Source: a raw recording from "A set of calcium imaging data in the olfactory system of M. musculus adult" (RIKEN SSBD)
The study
In vivo two-photon GCaMP imaging of sensory neurons, their axon terminals in glomeruli, and mitral/tufted cells, comparing activity during nasal airflow (natural breathing, artificial sniffing or continuous flow) and during odors at several dilutions.

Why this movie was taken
It is one recording of that collection, a slow full-field scan of the olfactory bulb in a living, tracheotomized mouse given jasmone (1:100, from the file name). Artificial sniffing, one cycle per 0.6 s, is inferred. GCaMP3 reports calcium, inferred to be in mitral/tufted cell dendrites in glomeruli. Both panels show the same 509 x 509 µm field (1.99 µm per pixel). Left: fluorescence in gray, fixed contrast. Right: dF/F against the mean of 48-53 s, blurred: black no change, red +30%, yellow +80%, white +150% or more, blue -25%, cyan -50%. 88 frames, 0.429 s apart, 3-frame running mean, cover 39.9-77.3 s of 81 s. Odor onset was not recorded; about 55 s is inferred from sampled trials of the series; offset is unknown. No motion or bleaching correction; single sniffs are not resolved, and flicker or banding may be aliasing.

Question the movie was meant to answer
Does fluorescence change around the presumed odor time, and if so where, when and in which direction?

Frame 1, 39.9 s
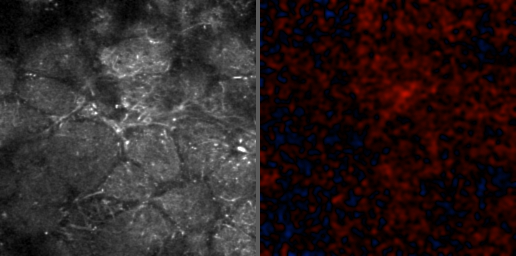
The glomerular layer of the olfactory bulb fills this field: rounded domains of neuropil, many roughly 80-150 µm across, separated by darker seams that probably hold periglomerular cell bodies and vessels. In the mouse, each glomerulus generally gathers the axons of sensory neurons expressing one odorant receptor. Those axons release glutamate onto the apical tufts of mitral and tufted cells, while local interneurons adjust the gain and can suppress neighbouring glomeruli. If GCaMP3 is indeed in mitral/tufted cells, the mottled texture inside each domain is their intermingled dendritic tufts, and the bright strands between domains are probably dendrites or other labelled processes. Sniffing matters doubly, since airflow carries odor to the epithelium and, in other work, can itself excite sensory neurons mechanically. The experiment asks which glomeruli jasmone recruits or suppresses on top of that rhythm.

About 15 s before the inferred odor onset, the network is at rest or weakly active. Calcium signal sits slightly above the later reference over much of the field, most clearly in a patch of neuropil just beneath the brightest glomerulus. That patch may reflect spontaneous or airflow-driven activity, but a single frame cannot exclude tissue movement; the diffuse excess could equally be bleaching before the reference period. Resting brightness differs between glomeruli, probably through indicator expression and depth as much as activity.

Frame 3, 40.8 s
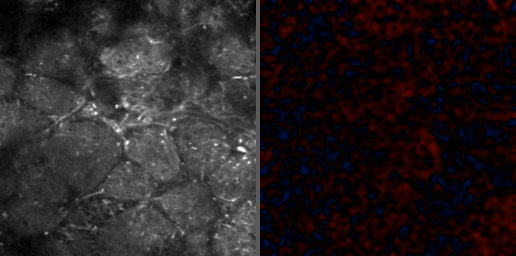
The mitral/tufted network is settling toward its resting level, as the elevated calcium signal under the brightest glomerulus fades to near reference within about 0.9 s, along with much of the diffuse excess around it. A fall this quick fits a brief burst of spontaneous or airflow-driven input ending, with calcium then cleared from the dendritic tufts as GCaMP3 releases it. My earlier suggestion that bleaching explained the diffuse excess now looks weak, since bleaching should decline slowly. Beating between scan and sniff rhythm could still produce such a drop, and the running mean hides its true speed.

A faint excess persists along one edge of the central glomerulus and in neuropil at the lower right corner. The edge may be local dendritic activity, but a slight focus shift could also leave a rim; dendrites and seams hold their positions, arguing against large sideways movement. No glomerulus shows a strong response.

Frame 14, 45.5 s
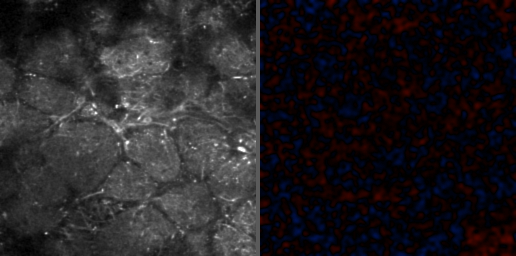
The mitral/tufted network idles through this interval, with weak calcium fluctuations of a few percent and no strong glomerular response about 10 s before the inferred odor onset. The patch below the brightest glomerulus brightens faintly every 1.3-1.7 s, near 41.6, 42.9 and 44.6 s. That spacing fits the 1.5 s beat expected when this slow scan samples a 0.6 s sniff cycle, so my single burst that ended is better read as sniff-locked activity, probably airflow exciting the sensory axons that feed these tufts. A slower rise of 1-2% spreads around 43-45 s across several neighbouring glomeruli and the seams between them, then falls back by 45.5 s. It outlasts one beat and ignores borders, suggesting shared drive or a slight focus change rather than input through one receptor type.

One large glomerulus below and beside the central one sits 2-3% under reference for about 2 s, then nears it. Interneuron inhibition is possible, but the reference comes later, so this glomerulus may simply be more active then. The central glomerulus's rim excess is gone, consistent with transient activity or focus drift. Neuropil in the lower right corner remains raised by about 4%, still unexplained.

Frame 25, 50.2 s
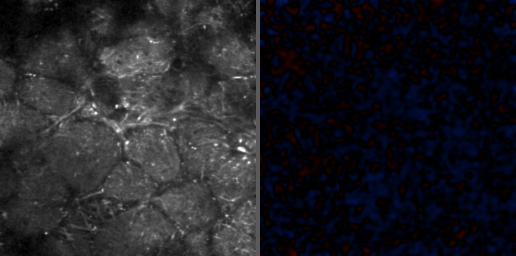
The mitral/tufted network stays unresponsive to any one input, still about 5 s before the inferred odor onset, while its weak shared fluctuation continues. Around 47-48 s the neuropil beneath the brightest glomerulus rises again by 1-2%, together with neighbouring glomeruli and the seams between them, then falls within about a second. By 50.2 s a dip of 1-2% spans most of the field, again ignoring glomerular borders. The dip reaches upper and lower territories together. A scan-sniff beat should reach them at different phases, so beating is a poor explanation. Wide interneuron inhibition, a lull in airflow-driven input or a slight focus change would all fit.

The lower right corner neuropil, raised until about 47.6 s, drops to reference by about 48.5 s. That fits local activity ending or a small focus shift better than slow bleaching. The reference window has now begun, so values near zero here are partly built in, and the dip means only that calcium signal is below that window's average. These swings set the noise level an odor response must exceed.

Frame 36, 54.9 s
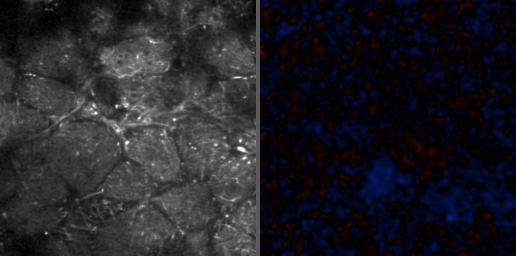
Two neighbouring glomeruli are losing calcium signal, the first sustained change here that roughly follows glomerular territories. The shared fluctuation continues at first: the central and lower field rises faintly around 51-52.4 s and is back near reference by 52.8 s. From about 53.2 s, the small glomerulus below the central one and the larger one beside it dip, and by 54.9 s both are about 5% below reference. The central glomerulus between and above them stays within noise.

A selective fall suggests that mitral/tufted tufts with ongoing activity are losing sniff-driven excitation or being inhibited, perhaps by periglomerular or short-axon cells. The small glomerulus is a good candidate, since before odor it carries one of the clearest 1.5 s ripples expected from sniff-locked calcium sampled by this scan. The start precedes the inferred 55 s onset, so either odor arrived slightly earlier or this is spontaneous. The larger glomerulus also sat low around 43-45 s, so its reference activity may simply be high. Dendrites and borders stay in place, making sideways movement unlikely, though a slight focus change is not excluded.

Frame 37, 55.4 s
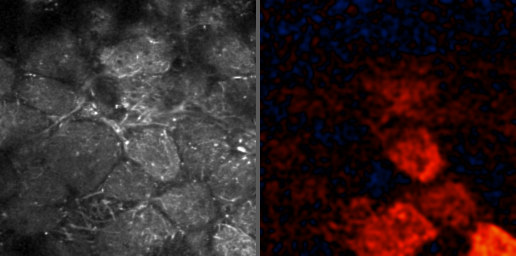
Several glomeruli are recruited together, and the timing makes jasmone arriving at the epithelium the likely cause. Within one frame calcium rises to about +35% in the lower right corner neuropil and nearly +20% in the central glomerulus and a large one at the lower edge; the patch beneath the brightest glomerulus rises more weakly, to about +12%. Because these territories light up while adjacent ones stay near reference, odorant receptors with different affinities probably drive glutamate release onto particular mitral/tufted tufts, unlike the earlier border-ignoring fluctuation. Dendrites hold position, so movement is unlikely to explain it. The whole upper field is still flat and the rise grows toward the lower edge, as expected if a scan running downward caught the onset partway. The running mean also dilutes a sudden onset, so the true jump may be larger.

The larger lower right glomerulus reverses from dip to about +13%, so my suggestion of sustained inhibition there no longer holds. The small glomerulus below the central one remains near or slightly under reference: inhibition or missing excitatory input both fit.

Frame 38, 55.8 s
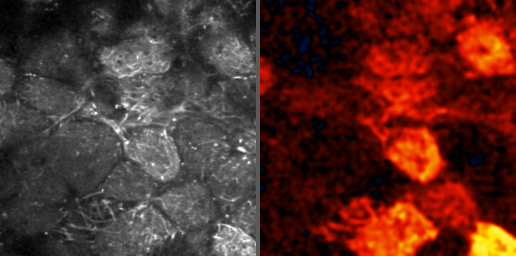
Jasmone's drive is strengthening and reaching more glomeruli: within one frame the upper right glomerulus goes from near reference to about +40%, the brightest glomerulus and one at the left edge reach about +20%, and the lower right corner reaches about +80%. The central and large lower glomeruli both double, to about +40%. The new recruitment in the upper field is probably not truly later. At 55.4 s the rise was confined to territories below a line across the field, as when a scan running from the top catches a shared onset partway.

Calcium also rises in thin processes outside the glomeruli, including the strand above the central glomerulus and looping fibres beside the large lower one. These are probably dendrites of mitral/tufted or other labelled cells, perhaps carrying spikes as well as local synaptic calcium. The large left glomerulus and the neuropil right of the central one stay near reference, so recruitment remains selective. The small glomerulus below the central one is back near reference, weakening the case for inhibition there.

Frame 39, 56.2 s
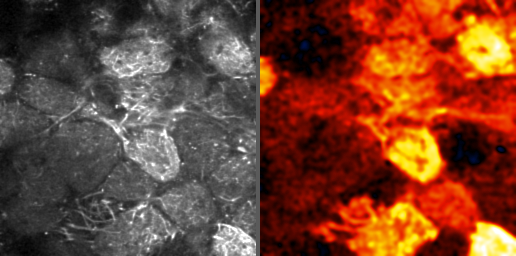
Jasmone-driven excitation is still building in the glomeruli already recruited, probably as sensory axons keep releasing glutamate and calcium accumulates in mitral/tufted tufts over successive sniffs. The upper right glomerulus climbs to about +90%, the central one to about +75% and the lower right corner neuropil to about +120%, while the brightest glomerulus more than doubles its earlier rise and the left-edge one roughly triples. The large lower glomerulus gains less, reaching +60%, and its weakly driven lower right neighbour reaches about +34%. Smaller relative gains in these lower rows support a scan offset, with lower rows catching the onset first, though weaker drive would also fit. The three-frame mean turns even an abrupt onset into such a ramp.

Calcium also strengthens along the strands above the central glomerulus, as expected if dendrites carry spikes or spreading depolarisation beyond the tufts. The core of the neuropil right of the central glomerulus stays near reference while its margins brighten slightly beside the strong responders. Absent receptor input suffices to explain the core; suppression is not yet visible.

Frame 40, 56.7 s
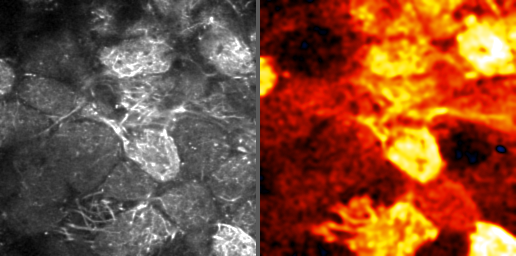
Jasmone-evoked excitation is levelling off in the lower glomeruli while still climbing higher in the bulb field. The upper right glomerulus averages about +115%, its brightest parts near +150%; the brightest glomerulus and the patch beneath it reach about +70%, and the central one climbs to about +90%. The large lower glomerulus gains little, the lower right corner settles near +130%, and the lower right glomerulus slips from about +34% to +29%. Lower territories thus ramp for about three frames and stop, as a three-frame mean would render an abrupt onset caught partway through a scan. My earlier idea of calcium accumulating over successive sniffs is therefore not required.

Calcium also rises along the strands above the central glomerulus, still fitting depolarisation or spikes in labelled dendrites. The large left glomerulus gains a faint, diffuse excess of about 15%, perhaps weak input or out-of-focus light. The core of the neuropil right of the central glomerulus and the upper left territory stay near reference, so recruitment remains selective without clear suppression.

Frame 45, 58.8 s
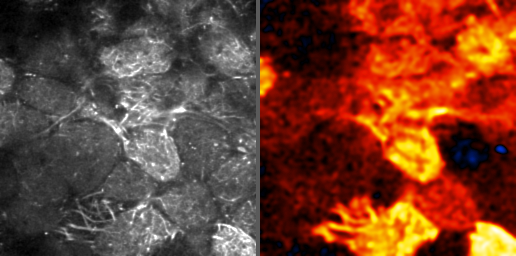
Jasmone's response is separating into fading, persistent and still-rising components. From about 57.1 s the upper right and brightest glomeruli each lose over 40% of their rise, the upper right falling from about +110% to +60-65%. The left-edge glomerulus loses about a third, the central one a quarter and the lower right corner less than a fifth, while the large lower glomerulus and the strand above the central one hold. Sensory-neuron adaptation, presynaptic inhibition of axon terminals or periglomerular feedback could cause the fading; the persistent glomeruli argue against all drive having stopped. Scan-sniff beating, which should rise and fall about every 1.5 s, cannot produce such a sustained decline. Neuropil between the upper right and central glomeruli keeps climbing, to nearly +50%, as its neighbours fade, so its drive probably builds slowly.

The core of the neuropil right of the central glomerulus sinks to about 4% below reference, small but beyond its resting fluctuation, so suppression is now visible. Lateral inhibition could silence ongoing tuft activity there, but imaging of glutamate in other mice found that suppressed mitral/tufted calcium nearly always accompanied reduced glutamate input (PMC8059884), which makes lost excitation at least as likely. Slight focus drift is not excluded.

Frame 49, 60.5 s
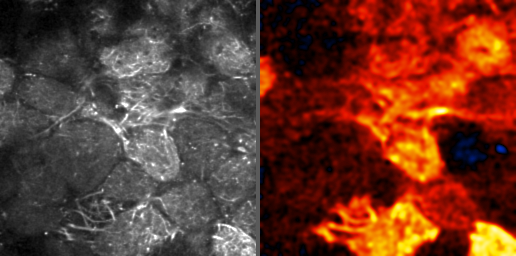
Jasmone's response is now in a slow decline, with most recruited glomeruli losing calcium gradually while their pattern persists. The upper right glomerulus slips from about +60% to +50%, the left-edge and central ones ease, and the large lower glomerulus and its lower right neighbour also dim slightly; the lower right corner stays strongest. So steady a fade in upper and lower territories alike is not scan-sniff beating. Sensory-neuron adaptation or presynaptic inhibition would fit, as would waning odor, but the offset is unknown.

Neuropil between the upper right and central glomeruli instead gains slightly, to just over +50%, extending a climb that has lasted since onset while nearby glomeruli peaked within about 1.5 s. This looks like a slowly building or disinhibited input of its own; in other mice some glomeruli receive glutamate that facilitates over repeated sniffs (PMC8059884). The strand above the central glomerulus stays high, so its dendrites probably remain depolarised.

The suppressed neuropil right of the central glomerulus has stopped deepening and holds its shape, which favours sustained inhibition or lost excitation over progressive focus drift.

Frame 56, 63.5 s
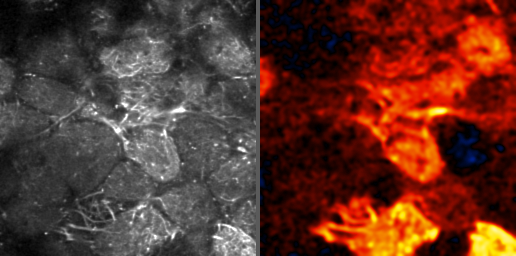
Jasmone's response keeps fading unevenly, with some glomeruli losing calcium while others stay strongly driven. After a brief hold to about 61.4 s, the upper right and central glomeruli ease to a little over +40%. The weakly recruited lower right glomerulus and the neuropil at the right edge sink toward reference, while the large lower glomerulus and the lower right corner lose only about a tenth of their rise. GCaMP3 decay alone should not sustain such signals about 8 s after onset, so sensory axons are probably still releasing glutamate. Waning odor would drop low-affinity inputs first, but the upper right glomerulus peaked high and still fades, so adaptation or presynaptic inhibition probably differs between glomeruli.

The neuropil between the upper right and central glomeruli now slips back to about +43%, having peaked some 4 s after most of its neighbours, so a slowly building input remains the better reading. The strand above the central glomerulus stays high.

The suppressed neuropil beside the central glomerulus persists, so any lateral inhibition must be maintained by the remaining activity; lost excitation still fits. A small bright spot beside it drifts back toward reference, perhaps through slight tissue movement.

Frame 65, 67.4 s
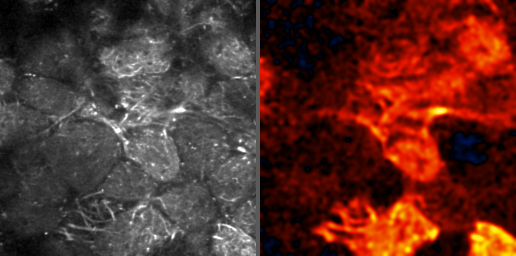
Jasmone's drive starts to end in the last second of this interval, first in lower territories. Through about 66.5 s the slow decay simply continues, with the lower right corner still near +80% and the large lower glomerulus above +50%. By 67.4 s the corner has dropped to about +60% and the lower glomerulus to about +44%, larger falls than the earlier ripple. The upper right and central glomeruli ease to about +35% with little extra fall yet. If rows are scanned from the top, a shared odor offset caught partway should show first in lower rows, as here. Until this fall, signals so high about 12 s after onset imply continuing glutamate release, with adaptation or presynaptic inhibition probably trimming it at different rates.

The strand above the central glomerulus now eases too, its dendrites probably following the declining tuft drive. The weak lower right glomerulus rises faintly around 65.7-66.1 s, no more than a sniff-beat ripple, then falls by 67.4 s with its neighbours.

The suppressed neuropil beside the central glomerulus persists, perhaps slightly shallower. If lateral inhibition causes it, weakening as its neighbours fade would be expected, but the change is near noise.

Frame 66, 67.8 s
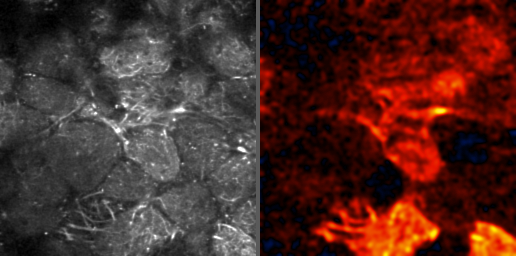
Jasmone's response is falling fast across most of the field: the upper right glomerulus loses over 40% of its remaining rise in one frame, from about +38% to +21%, and the brightest glomerulus and the right-edge neuropil also drop by about a third. The central glomerulus falls to about +24% and the lower right corner from about +60% to +49%, while the large lower glomerulus loses little more. The lower rows began to fall about a frame before the upper ones, as expected for a shared offset caught partway through a downward scan. Sensory input is therefore probably ending everywhere as odor leaves, with calcium cleared or release declining more slowly in some tufts.

Between the upper right and central glomeruli, a small round glomerulus holds near +35% as its surroundings fade. It is the slowly rising neuropil seen earlier, and its separate course supports its own receptor input.

The suppressed neuropil beside the central glomerulus persists, and the small glomerulus below falls back to reference, so the fading excitation has not yet released the suppression.

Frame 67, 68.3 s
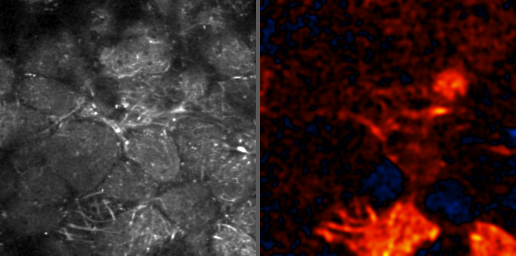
Jasmone's drive is now collapsing in most recruited glomeruli, making odor offset around 67-67.5 s likely. The upper right and brightest glomeruli reach near reference, and the central one falls from about +24% to +8%. The lower right corner is falling too, to about +33%, and the large lower glomerulus loses several percent more, so these share the offset but clear more slowly. The small round glomerulus between the upper ones barely changes although its surroundings fade, perhaps through continuing receptor input or prolonged depolarisation.

The suppressed neuropil right of the central glomerulus returns to reference as that glomerulus fades. My earlier statement that suppression had not been released no longer holds; release of lateral inhibition or return of ongoing excitatory input at odor offset would both fit this timing.

Meanwhile, the small glomerulus below the central one and the lower right glomerulus dip by about 3-4%, the same pair that dipped before onset. Both may have ongoing airflow-driven activity sensitive to odor switching, or to inhibition from the still-active lower glomerulus. Adjacent rise and fall at bright processes near the right edge suggests slight tissue movement there.

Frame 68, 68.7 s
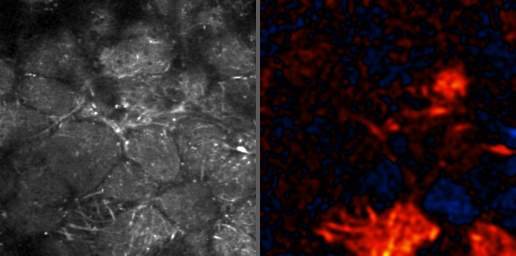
Excitation has now ended in the central glomerulus, which falls from about +8% to near reference, and the weak excess across the upper bulb field disappears, with scattered territories slightly below reference. That completes the collapse there within about 1.5 s, fitting loss of glutamate release after odor offset, followed by calcium clearance and GCaMP3 decay. The strand above the central glomerulus dims to about +18%, so its dendrites probably follow the falling tuft drive.

The lower right corner loses over a third of its remaining rise, to about +19%, while the large lower glomerulus falls from about +35% to +28% and the small round one only to +30%. Since their neighbours have cleared, slow indicator decay alone is a poor explanation for the last two; lingering odor at high-affinity receptors or prolonged tuft depolarisation is likelier.

The formerly suppressed neuropil beside the central glomerulus edges just above reference, as expected if suppression has lifted, though this is near noise. The lower right glomerulus deepens to about -5% while the small one below the central glomerulus stays near -3%. The right-edge process still shows paired rise and fall, probably movement.

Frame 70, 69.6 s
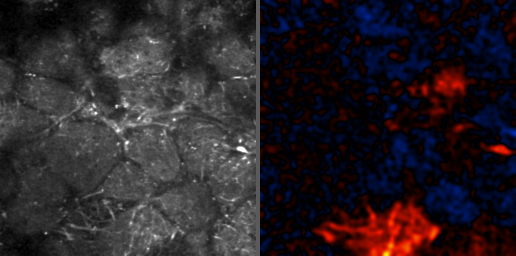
Jasmone-driven excitation now ends in the lower right corner neuropil, the strongest responder for most of the odor period. Its calcium falls from about +19% to +5% in the last 0.9 s, the tail of a smooth decline that began near 67 s, while its dendrites stay in place. It passed half its fall near 68.2 s, only about 0.4 s after the upper right glomerulus, so both probably lost their drive together and the corner cleared from a higher level more slowly. The large lower glomerulus fades slower still, from about +28% to +23%, so response strength does not predict persistence here.

The small round glomerulus is now fading, from about +30% to +17%, with the latest half-fall of the clear responders, and the strand above the central glomerulus nearly clears, consistent with waning tuft drive. In other mice, glutamate input to some glomeruli also returns slowly after odor offset (PMC8059884).

The central glomerulus and much of the upper field sink 3-4% below reference. Reduced airflow-driven activity or lingering inhibition could cause this, but bleaching or ordinary fluctuation fits too. The lower right glomerulus stays dipped by about 5%.

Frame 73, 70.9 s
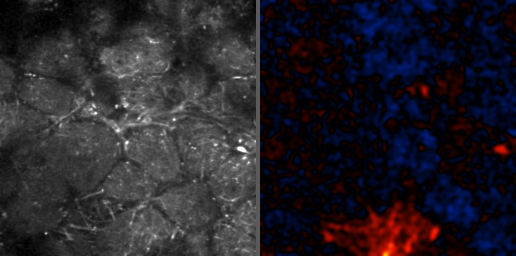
Jasmone's excitation is giving way to a mild after-suppression in several glomeruli it had recruited. The central glomerulus sinks to about 5% below reference within its own borders, the brightest glomerulus and surrounding upper field dip similarly, and the lower right corner neuropil passes from about +5% to -5% by 70.9 s. The large unrecruited left glomerulus stays near reference, so uniform bleaching, which I had left open, is now a weaker explanation. Lingering interneuron inhibition, hyperpolarised tufts or adapted sensory axons carrying less airflow-driven input would fit; uneven focus drift is not excluded.

The small round glomerulus fades to under +5%, as its drive wanes, while fine processes beside it remain raised. The large lower glomerulus loses about a third of its remaining rise, from +23% to +15%, a slow tail that probably reflects waning glutamate release or prolonged depolarisation.

The lower right glomerulus remains dipped by about 6%. Inhibition from its still-active neighbour could maintain this.

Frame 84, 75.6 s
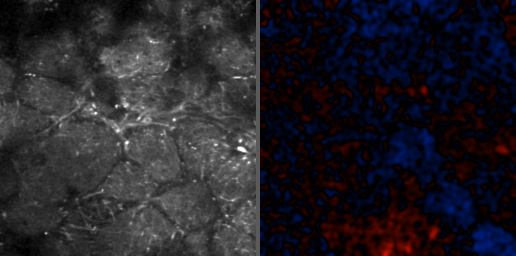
The last strong jasmone response is winding down, while after-suppression persists in glomeruli that have already lost their drive. Calcium in the large lower glomerulus declines gradually, to perhaps half its rise at 70.9 s, and its looping processes dim too. About 7 s after the likely odor offset, GCaMP3 decay alone is too fast to explain this tail; slow odor clearance at its receptor or prolonged tuft depolarisation fits better.

The lower right corner, once the strongest responder, sinks to a clear dip by about 72 s and stays there, alongside the central glomerulus. Unlike them, the neuropil right of the central glomerulus, suppressed during odor, hovers faintly above reference, perhaps a weak rebound, though it flickers near noise. These opposite signs favour glomerulus-specific adaptation or hyperpolarisation over bleaching.

The lower right glomerulus stays dipped although its active neighbour has faded, weakening my idea that this neighbour's inhibition maintains it.

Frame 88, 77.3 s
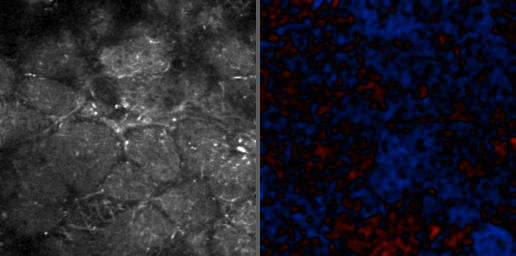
The mitral/tufted network is almost back to idling as the recording ends, with the last jasmone-driven calcium draining from the large lower glomerulus. Its remaining rise fades patchily to only about +3%, nearly 10 s after the likely odor offset, as expected if drive or depolarisation there waned slowly.

The lower right corner keeps its dip of 8-9% within its borders, so after-suppression lasts at least 5 s there. The central glomerulus also stays about 5% low, the lower right one remains dipped, and by 77.3 s the small glomerulus below the central one dips too. That late dip spreads faintly across borders and the upper field, so it resembles the shared fluctuation seen before odor more than new inhibition.

The neuropil right of the central glomerulus stays within about 2% of reference, rising faintly around 76.4-76.9 s and falling back, so the weak rebound I suggested remains unproven. Whether the suppressed glomeruli recover fully remains unseen.

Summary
In a mouse glomerulus, axons of sensory neurons expressing one odorant receptor generally excite mitral/tufted tufts, while local interneurons adjust gain and can suppress neighbours. From 39.9 to about 53 s the network idled, with slow calcium fluctuations that ignored glomerular borders and a weak 1.5 s ripple in particular glomeruli, as expected if sniff-locked activity is sampled by this slow scan. From 55.4 s, presumably as jasmone arrived, a subset of glomeruli rose together, lower rows appearing first because the scan caught the onset partway. By 56.7 s the upper right glomerulus averaged about +115% and the lower right corner +130%, and labelled processes between glomeruli, probably dendrites, brightened too. A small round glomerulus climbed until about 60 s instead. The core of the neuropil right of the central glomerulus fell about 4% below reference by 58.8 s. Excitation then declined at different rates, as adaptation, presynaptic inhibition or waning odor would produce. From about 67 s most glomeruli began losing signal together, suggesting odor offset. Upper ones cleared within about 1.5 s, the corner by about 69.6-70 s, and the large lower glomerulus faded until 77.3 s. Several formerly excited glomeruli ended 4-9% below reference, perhaps through lingering inhibition, hyperpolarised tufts or reduced airflow-driven input.

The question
Yes: fluorescence changes close to the presumed odor time, mostly upward and within particular glomeruli. The rise starts at 55.4 s, peaks in most glomeruli by about 57 s, and largely collapses between 67 and 70 s. The frames at 55.4, 60.5 and 68.3 s show this against the weak baseline fluctuation. Two other jasmone trials of the same field repeat the pattern, with half-rise times within about 0.3 s. The clearest decrease during odor lies right of the central glomerulus, but is only a few percent (60.5 s); dips after the response reach 5-9% (77.3 s). The movie answers where, when and in which direction clearly, but the cause only partly: odor timing was not recorded, no blank trial is available, and scan order and running mean blur onsets. It cannot separate odor from airflow effects or confirm the labelled cell type.

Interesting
1. Glomeruli switch off at different speeds after a shared start. Half of the fall is complete at 67.8 s in the upper right glomerulus, 68.2 s in the corner, 68.5 s in the large lower one and 69.4 s in the small round one, which also rose late. The slow ones are not the strongest. The upper right and corner come before the lower and round ones in all three trials, so I am confident of that, unsure of the cause. Receptor-specific odor clearance or prolonged tuft depolarisation could explain it. Imaging sensory axons and tufts together, with measured odor offset, would separate these.

2. Before odor, the small glomerulus below the central one and the patch under the brightest glomerulus carry the clearest 1.5 s ripple in all three trials, while the large left one has almost none. Its phase shifts from upper to lower rows, as a real sniff-locked signal should. Airflow-driven sensory input is likely, so the bulb is not silent at rest. Faster scanning with airflow stopped would test it.

3. The neuropil right of the central glomerulus is weakly suppressed during odor and recovers by about 68.3 s. Lateral inhibition could do this, but in other mice suppressed mitral/tufted calcium nearly always accompanied reduced glutamate input (PMC8059884). I am fairly confident of suppression, since the same core dips in the other trials, less of mechanism. Imaging glutamate and calcium together would test it.

4. The lower right corner passes from strongest response to a dip lasting at least 5 s, again in all three trials. It may reflect adapted sensory axons or hyperpolarised tufts. Longer recordings with a calcium-insensitive reference, and airflow stopped after odor, would help.

